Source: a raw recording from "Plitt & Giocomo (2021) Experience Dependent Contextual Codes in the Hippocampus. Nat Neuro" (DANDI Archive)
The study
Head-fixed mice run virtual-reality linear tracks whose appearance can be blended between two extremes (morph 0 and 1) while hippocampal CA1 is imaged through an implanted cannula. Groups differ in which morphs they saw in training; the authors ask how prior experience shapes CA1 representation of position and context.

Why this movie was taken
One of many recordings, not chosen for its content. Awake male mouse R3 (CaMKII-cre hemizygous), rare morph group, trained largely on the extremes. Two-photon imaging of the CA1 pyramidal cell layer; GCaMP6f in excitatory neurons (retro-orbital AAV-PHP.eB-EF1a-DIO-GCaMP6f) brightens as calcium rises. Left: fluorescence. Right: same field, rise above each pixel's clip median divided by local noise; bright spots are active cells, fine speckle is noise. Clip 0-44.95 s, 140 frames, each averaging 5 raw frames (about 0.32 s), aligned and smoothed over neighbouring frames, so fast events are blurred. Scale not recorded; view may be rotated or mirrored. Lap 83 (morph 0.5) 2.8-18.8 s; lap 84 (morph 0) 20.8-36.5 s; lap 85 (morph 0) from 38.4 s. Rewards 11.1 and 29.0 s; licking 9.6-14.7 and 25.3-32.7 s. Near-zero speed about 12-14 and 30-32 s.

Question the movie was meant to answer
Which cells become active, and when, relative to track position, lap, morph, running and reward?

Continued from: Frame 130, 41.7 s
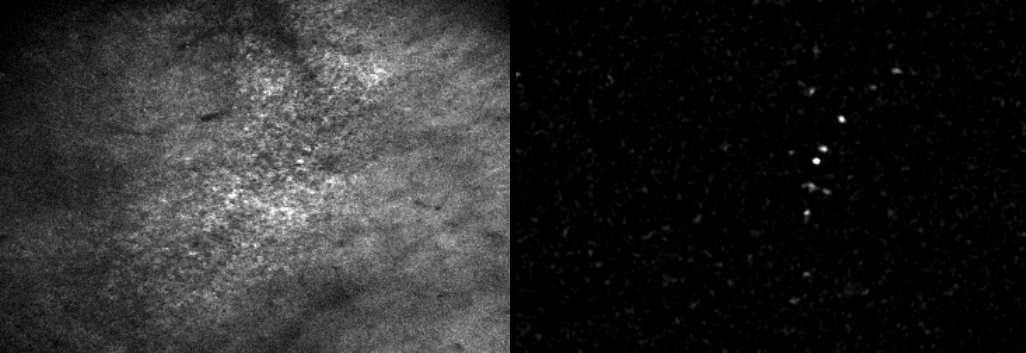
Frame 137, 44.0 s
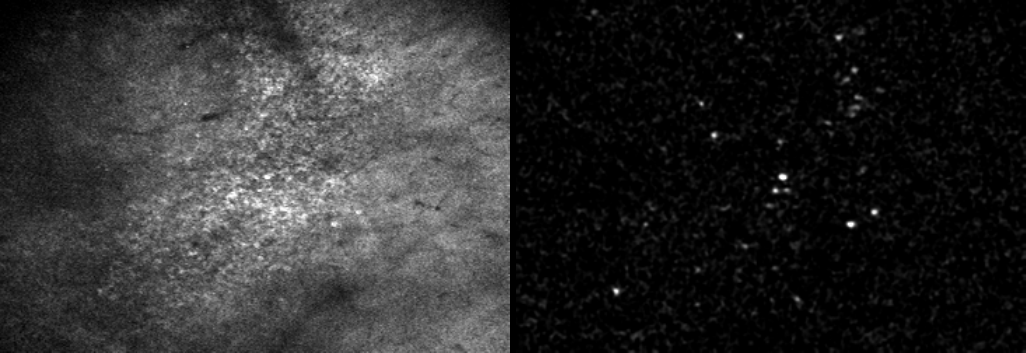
CA1 turns over its ensemble completely as the animal continues through lap 85, and repeats lap 84 only in part from here on. The dominant mid-band cell nearly vanishes by 42.4 s, while a cell just beyond it in the band strengthens from 42.0 s and holds to 42.7 s, with weaker neighbours on both sides; this same cell fired at a similar place in lap 84, near 210 to 245 cm. A distant cell joins at 42.0 s and is still visible at 43.3 s, outlasting this trio, so neighbours share timing here but the layer as a whole does not.

Around 43.3 s a new group appears. Four of its members strengthen by 43.7 s, and three weaken by 44.0 s, when another mid-band cell and a remote one rise. One of the four, and a weaker cell at 43.0 to 43.3 s, match cells of lap 84. They peak 5.3 and 4.9 s into this lap against 8.0 and 7.0 s into lap 84, yet near the same distances, about 285 to 290 and 275 cm. They therefore follow position rather than elapsed time, and not speed either, since the animal now runs at about 34 cm/s where it had crawled at 4 to 15.

The first of them was among the cells active at reward in lap 84. It fires here with no licking and no reward, so it marks the place. Most other lap 84 cells from this stretch stay silent, including the very strong one that preceded reward, as if slowing, licking or expecting reward had helped drive them.

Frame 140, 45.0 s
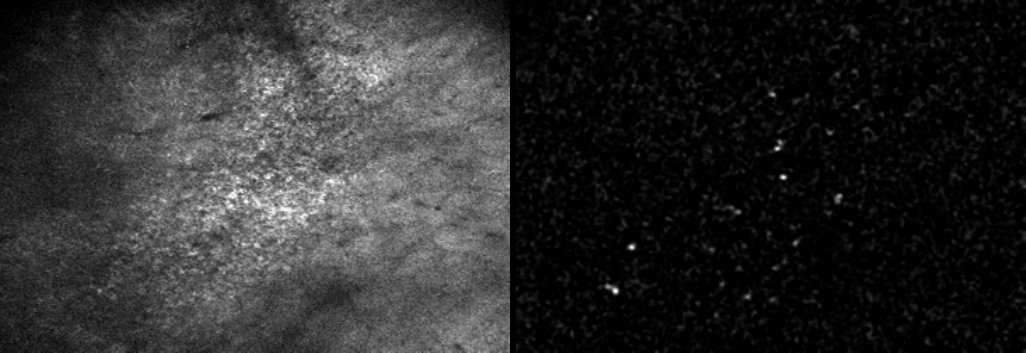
CA1 narrows from a broad, scattered ensemble to a few cells as lap 85 continues, and the clip ends with the animal running past the places where it was rewarded in the two earlier laps. Two cells at the band's margin fade one after the other, the first by 44.3 s and its brighter neighbour by 44.6 s, and the weak companions of the mid-band cell also disappear. These cells had probably stopped firing. The mid-band cell peaks through 44.3 s, then declines but stays visible, consistent with calcium clearing after a burst.

The remote cell remains strong to the end with a small companion signal, and another cell nearby joins by 44.6 s. Two touching mid-band cells, faint at 44.0 s, trade dominance as the lower one strengthens. The last two frames share almost the same speckle, probably from smoothing, so their apparent persistence is weak evidence of continued firing.

By 44.0 s the animal is at 305 cm, beyond the 291 and 295 cm reward points, without having licked, stopped or been rewarded. None of the clear cells of this last second was active over the same stretch of lap 84, which the animal entered from a rewarded stop. The turnover still looks like a sequence of fields, but the map that held within morph 0 earlier in the lap is not repeated here. In other work, CA1 maps degrade when mice disengage from a task on an unchanged track (PMC9076532), and that may contribute.

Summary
CA1 pyramidal cells are mostly held quiet by inhibition, and a few fire bursts when their combined inputs are strong enough. Calcium enters with each burst, and GCaMP6f reports it as a signal that outlasts the spikes. In this movie activity passed through small, scattered, overlapping ensembles, most cells staying bright for about a second or less and a few for two to five seconds.

Lap 83 (morph 0.5) recruited about ten cells by 4.5 s, a largely different set by 8.1 s, and others through reward at 11.1 s. The stop left two strong cells, one lasting until about 15.5 s, and sequential activity returned from 15.2 s. Lap 84 (morph 0) ran through an almost entirely different set of cells, with one very strong cell just before reward (27.5-28.8 s), broad activity at reward (29.1 s), near silence at 31.0-32.0 s and a restart from 32.0 s. Lap 85, again morph 0, then repeated much of lap 84's sequence over the first 200 cm, and diverged from it near the reward site, which the animal ran past without licking.

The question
The movie answers much of this. The cells behave as place cells within morph 0: of about 16 cells strong over the first 200 cm of lap 85, some ten had fired within about 35 cm of the same place in lap 84. Two cells near 275 and 290 cm fired 2 to 3 s earlier in lap 85 than in lap 84, at a different running speed but the same position, so position, not time or speed, sets their firing. Running gates much of the rest, since activity is sparse in the stops (12.6-14.9 and 31.0-32.0 s) and recruitment returns with movement. Licking and reward alone do not explain the ensembles.

Lap 83 shared almost no cells with either morph 0 lap: none of 34 cells strong over its first 200 cm recurred at the same place in lap 84. A few late-track cells were shared. This is what remapping between morph 0.5 and morph 0 would look like, but only one such change is shown. Successive laps of the same morph shared cells in a recording from one other mouse but almost none in another, so lap-to-lap change without a change of morph is possible. Positions were sampled only every 2 s, and no morph 1 lap is included.

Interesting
1. The two cells that held through the lap 83 stop stayed at baseline in the lap 84 stop, although place (291 and 294 cm), reward, licking and immobility were nearly the same. Since most of the map changed between these laps, their code for the stop probably depends on context too. Confidence is moderate that they did not return, low for the cause, with one stop per morph. Test: follow them over many rewarded stops in morphs 0, 0.5 and 1.

2. Laps 84 and 85 agree over the first 200 cm but share only about three of 27 cells from 200 to 300 cm, where the animal slowed, licked and was rewarded in lap 84 but ran on in lap 85. One cell active at reward in lap 84 fired again there without reward, while the strongest pre-reward cell did not. Slowing or reward expectation may recruit a second population on top of place cells; in other work part of CA1 tracks position relative to reward (PMC12229899), and maps degrade when mice disengage (PMC9076532). Confidence is moderate for the divergence, low for the cause. Test: compare rewarded and unlicked morph 0 laps matched for speed.

3. At least three cells active at reward in lap 84 fell silent during the stop and were active again by 33.0 s. Movement may gate firing within a field still occupied. Confidence is moderate for the return, low for the cause. Test: impose brief stops inside and outside each cell's field.

4. One cell at the band's margin was strong in both between-lap gaps (19.4-21.0 and 37.2-38.5 s) and at no other time. It may mark the gap itself or the approach to a new lap. Confidence is moderate, from two gaps; it was not seen in the part of a gap before lap 83. Test: vary gap length and see whether its firing follows the lap end or the lap start.

